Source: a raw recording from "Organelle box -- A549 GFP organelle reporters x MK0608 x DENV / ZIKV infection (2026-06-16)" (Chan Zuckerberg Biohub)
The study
Live A549 human lung adenocarcinoma cells carry one GFP organelle marker and one mCherry virus reporter. Wells combine MK-0608, an inhibitor of viral genome replication, or its solvent DMSO with no infection or with dengue or Zika virus. Here the cells are uninfected, with 30 µM MK-0608. Top left: GFP-SEC61B (endoplasmic reticulum). Top right: label-free phase, one plane. Bottom left: mCherry pAL17, a Zika translocation sensor; from general knowledge, not the record, such sensors sit in the endoplasmic reticulum and move into the nucleus when cut by viral protease. Bottom right: merge, GFP green, mCherry magenta.

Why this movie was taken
It is one of 7 fields of this drug-only condition, filmed beside uninfected DMSO and Zika-infected wells with or without drug. Spinning-disk confocal, 4 frames at 0, 6, 12 and 18 h after the first; 0.353 µm per pixel. GFP is a maximum projection that may not span the cells' depth; mCherry's projection is not stated. Gamma is 0.7, bright parts can saturate, and bleaching, drift and focus are uncorrected. Events between frames are unseen, and fields may overlap.

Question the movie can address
With drug but no virus, what do the cells, the endoplasmic reticulum marker and the sensor look like over 18 h, and does anything change?

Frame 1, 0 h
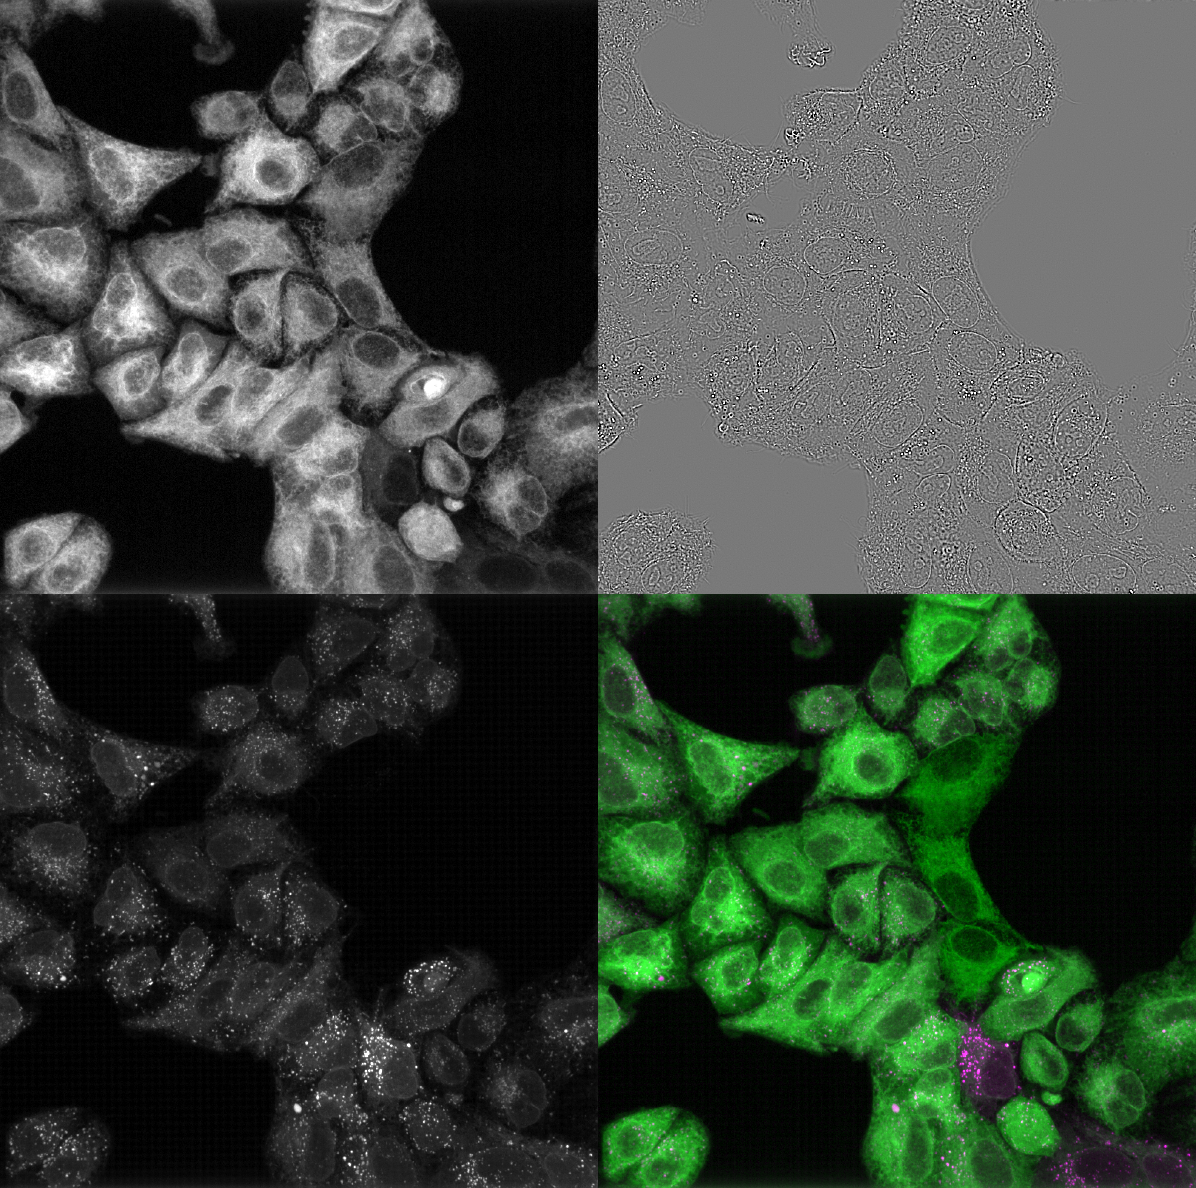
These A549 cells grow as a connected epithelial island, and their endoplasmic reticulum (ER) is where a flavivirus would make and process its polyprotein. SEC61B belongs to the Sec61 translocon, which threads new proteins into or through the ER membrane, so GFP-SEC61B outlines the ER and the nuclear envelope continuous with it. The sensor should stay outside the nucleus until viral protease cuts it. MK-0608, a nucleoside analogue, is aimed at the viral polymerase; without virus, this field tests whether the drug itself disturbs cells or mimics a sensor response.

At this first time point most cells are spread and touching, with a dense ER around the nucleus, thinning to a lacy periphery, and clear nuclear rims. One cell carries a compact SEC61B-rich body beside or over its nucleus, possibly stacked or aggregated ER, and a rounded neighbour could be entering mitosis or detaching. The sensor lies mainly in cytoplasmic puncta, with faint nuclear outlines and a weak haze over most nuclei that is usually dimmer than the surrounding cytoplasm, so there is no clear translocation. The puncta may be lysosomes, where mCherry stays fluorescent (PMC3931630), or sensor aggregates. Expression is uneven: a few cells have abundant sensor but little SEC61B, while three neighbours along the free edge have ordinary SEC61B levels and no detectable sensor, probably reflecting separate transgene delivery or silencing.

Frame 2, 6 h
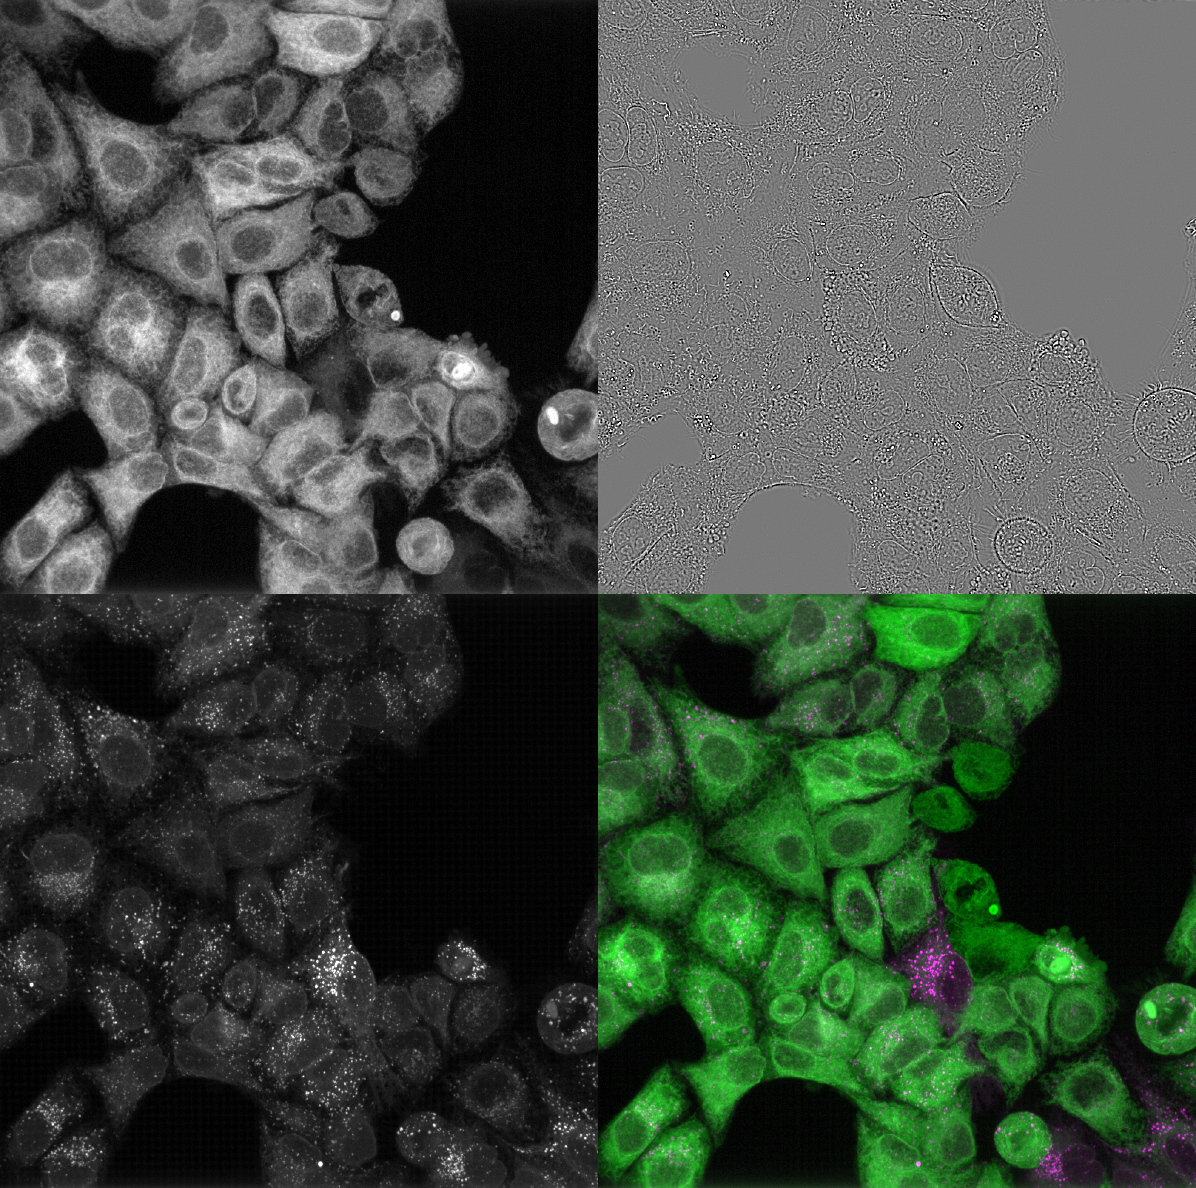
The island is still motile and probably proliferating under MK-0608: cells spread into former gaps, closing more than half of the gap area away from the main free edge, and the separate pair below the sheet now meets its neighbours. That edge itself has not advanced. The cells there that have SEC61B but no detectable sensor have rounded up or drawn apart, and I count about three before and four now, including two small adjacent ones that may be daughters of an unseen division. Another of the four is rounded, with sharply bounded, irregular SEC61B-free areas that are probably mitotic chromosomes, though vacuoles are possible. It also holds a bright SEC61B spot, so such accumulations are not confined to one cell.

Two large round cells bristle with what look like retraction fibres, and each has a central zone poor in SEC61B, as expected when chromosomes exclude ER in a dividing cell. One stands where a cell was already rounded before; if it is the same one, six hours would be long for normal mitosis. The other holds a bright SEC61B patch that also contains sensor. The cell with the compact SEC61B body still appears to carry it, but its edge is now scalloped with blebs, which can mark injury but also occur in living, moving cells. Without the DMSO field, none of this can be assigned to the drug.

Most cells keep a reticular ER and clear nuclear rims, and the sensor stays in cytoplasmic puncta without clear nuclear accumulation.

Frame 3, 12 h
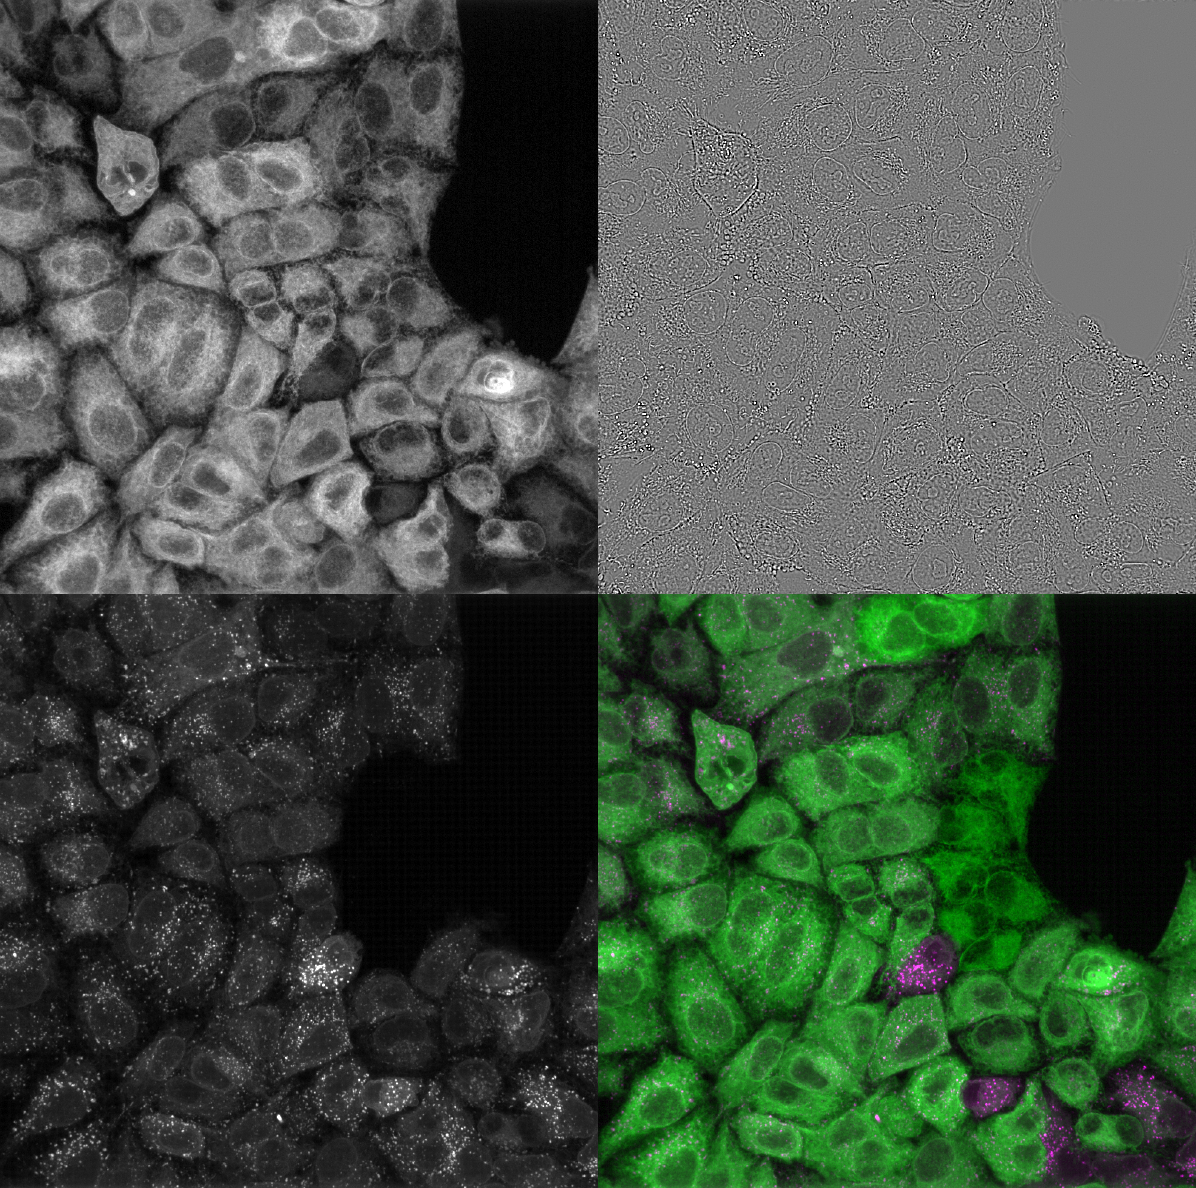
The epithelium keeps growing and closing over under MK-0608: cells have filled nearly all the inner gaps and now pack more densely, and the sensor-negative stretch of the free edge has moved forward by roughly 20 µm, although an open area remains beyond it. The cells there have respread, and this patch, with SEC61B but no detectable sensor, now holds about six cells. Beside it, in the place of two neighbouring sensor-positive cells seen at 0 and 6 h, lies a tight cluster of four small cells with flattened nuclei, as if both had divided. Proliferation therefore probably continues, although migration into the field also contributes.

The cell with the compact SEC61B body is still attached at the sheet edge, with fewer blebs, which makes early death unlikely. Its body looks curled, perhaps an ER whorl, and carries some sensor as well as SEC61B. The large round cells no longer stand out; division, respreading or detachment are all possible. Another cell has pulled in from its neighbours, with areas free of both SEC61B and sensor and bright spots, suggesting mitosis or injury.

Elsewhere the ER stays reticular. The sensor remains punctate; weak diffuse signal overlies most nuclei, as at the start, and is stronger in a few high expressors, but without virus this is probably background.

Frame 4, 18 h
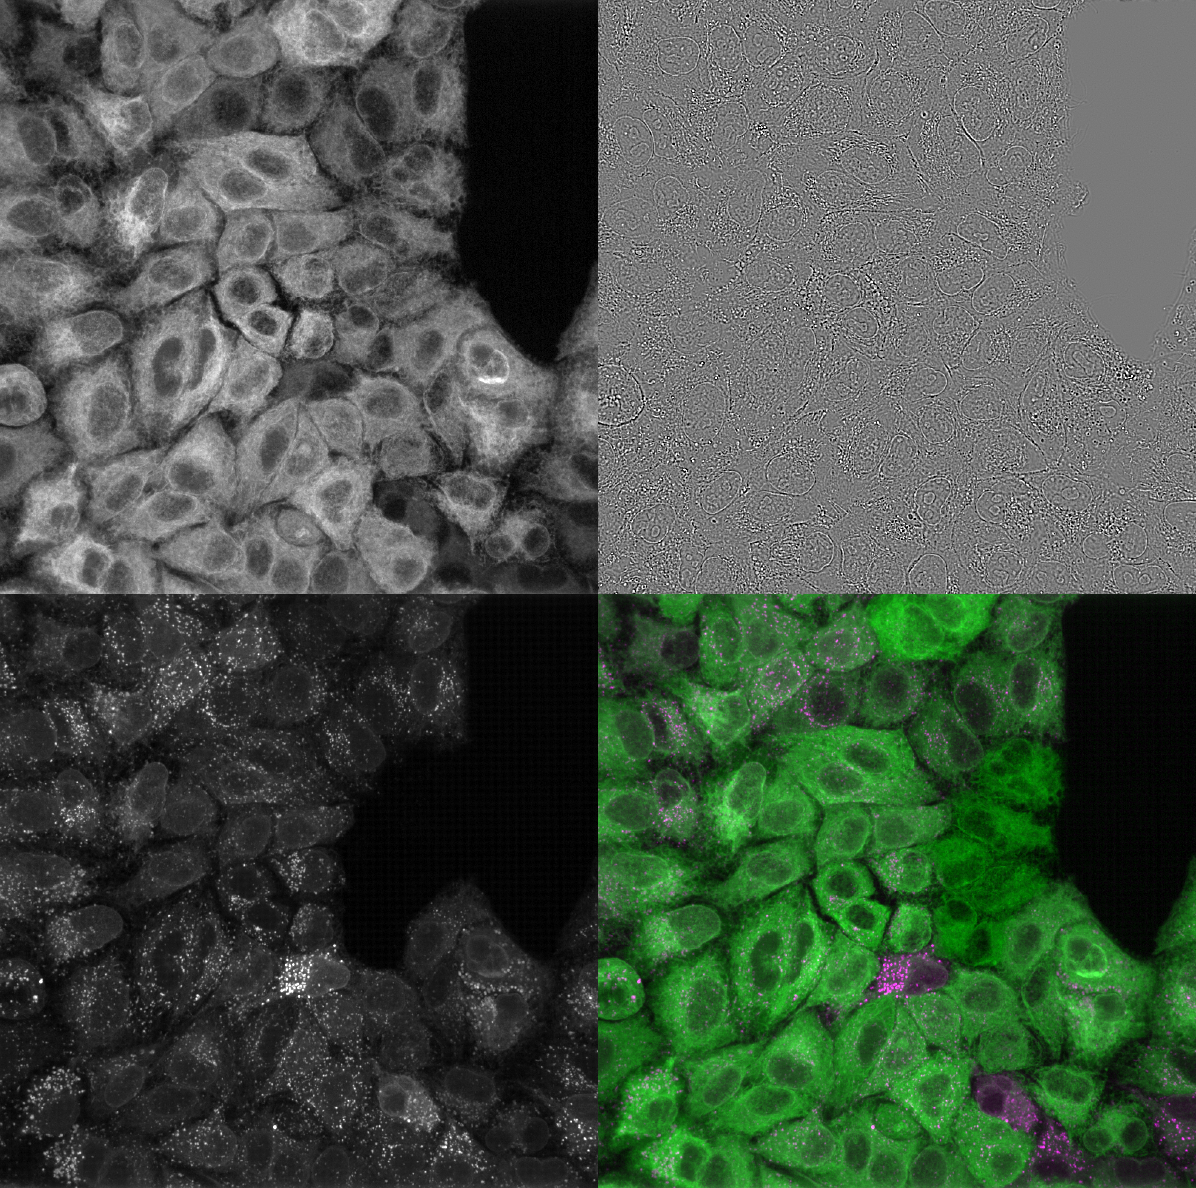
The epithelium remains intact and active after 18 h with MK-0608. Cells with SEC61B but no detectable sensor, still about six, have advanced a further 8 µm or so into the open area, more slowly than in the previous interval, while the inner sheet stays tightly packed. At least two of the four small clustered cells now have rounder nuclei and more cytoplasm, as expected of daughters growing after division. The pulled-in cell has gone, with flat cells and no obvious remnant there, so mitosis or respreading now seems likelier than injury, though it could have detached. A different cell has rounded, with an irregular SEC61B-poor centre that may hold mitotic chromosomes.

The abnormal ER body, if this is the same cell, has shrunk from a compact curl to a thin crescent along the nuclear rim. ER remodelling in a surviving cell would explain this, but a single change does not show that it is reversible. Elsewhere the ER stays reticular. The sensor remains mostly punctate; most nuclei carry a weak haze and a few a stronger one, probably leak or overlying ER. Thus I see no sheet-wide toxicity or sensor response, but only comparison with DMSO can exclude subtle drug effects.

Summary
A549 cells grow as an epithelial sheet. SEC61B marks their ER and nuclear envelope, where a flavivirus would process its polyprotein. The sensor should enter nuclei only after viral protease cuts it. MK-0608 targets the viral polymerase (PMC4862633), so without virus both reporters should stay at baseline.

At 0 h the cells formed a loose island covering about 63% of the field. Cover rose to 74% at 6 h and 86% at 12 h, when the inner sheet was nearly closed, and reached 88% at 18 h with one open area remaining. Its free edge did not advance in the first 6 h, then moved forward by roughly 20 µm and, more slowly, by about 8 µm. A pair of cells replaced by four small ones suggests proliferation, though immigration also contributes. Scattered cells were rounded or pulled in at every time point, several with chromosome-like zones free of ER, without a spreading wave of death. Most ER stayed reticular with clear nuclear rims, and the sensor stayed mainly in cytoplasmic puncta. One unusual SEC61B-rich body, compact at 0 h, looked curled at 12 h and had shrunk to a crescent at 18 h, if it belongs to the same cell.

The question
The movie answers the question partly. All four frames show attached, mostly spread cells, a reticular ER and a punctate sensor. The clear change is filling of the field, mostly between 0 and 12 h. Weak diffuse sensor signal overlies most nuclei from the start and is stronger in a few high expressors at 6, 12 and 18 h. Two DMSO fields look alike in this respect: a few brighter nuclei, puncta, and a similar modest rise in overall sensor signal. In a Zika-infected DMSO field, by contrast, median nuclear signal rose about fourfold by 18 h and nuclei became far brighter than the cytoplasm. Thus 30 µM drug causes no obvious sheet-wide toxicity or false sensor response here. The DMSO fields also filled in, from 74–79% to nearly full cover, but they started denser, so these few fields cannot exclude slower growth, occasional death or subtle ER stress. Nor does this movie test antiviral action.

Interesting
1. The SEC61B-rich body changes shape beside or over a nucleus. It also contains sensor, and a SEC61B spot nearly as bright in a sensor-negative cell shows none, so spillover of GFP light does not explain this. It could be stacked ER, which overexpressed ER membrane proteins are known to cause (PMC7804115), or an aggregate. Bright SEC61B accumulations also occur in DMSO cells, so the drug need not be the cause. Its identity and reversibility are uncertain. Electron microscopy, z-stacks and frequent imaging at different expression levels would test this.

2. Reporter-imbalanced cells cluster: cells with ordinary SEC61B but no detectable sensor increase from three to about six by 12 h and stay at about six. Heritable silencing or loss of the sensor within a clone could explain it; relatedness is moderately likely. Sensor-negative cells also occur in DMSO, so this is probably a property of the cell line. Lineage tracking, sorting and transgene copy number would help. Sensor-rich cells with diffuse nuclear signal should be included, to learn whether high expression causes leak.

3. Two nuclei appear to share one SEC61B-bright cell at 6, 12 and 18 h, near a cell with one visible nucleus at 0 h. This could mean failed cytokinesis or two tightly apposed daughters; I have low-to-moderate confidence. Cells that look binucleate or have lobed nuclei also occur in DMSO. A membrane dye, DNA label and imaging every few minutes, with binucleate counts in drug and DMSO wells, would decide.

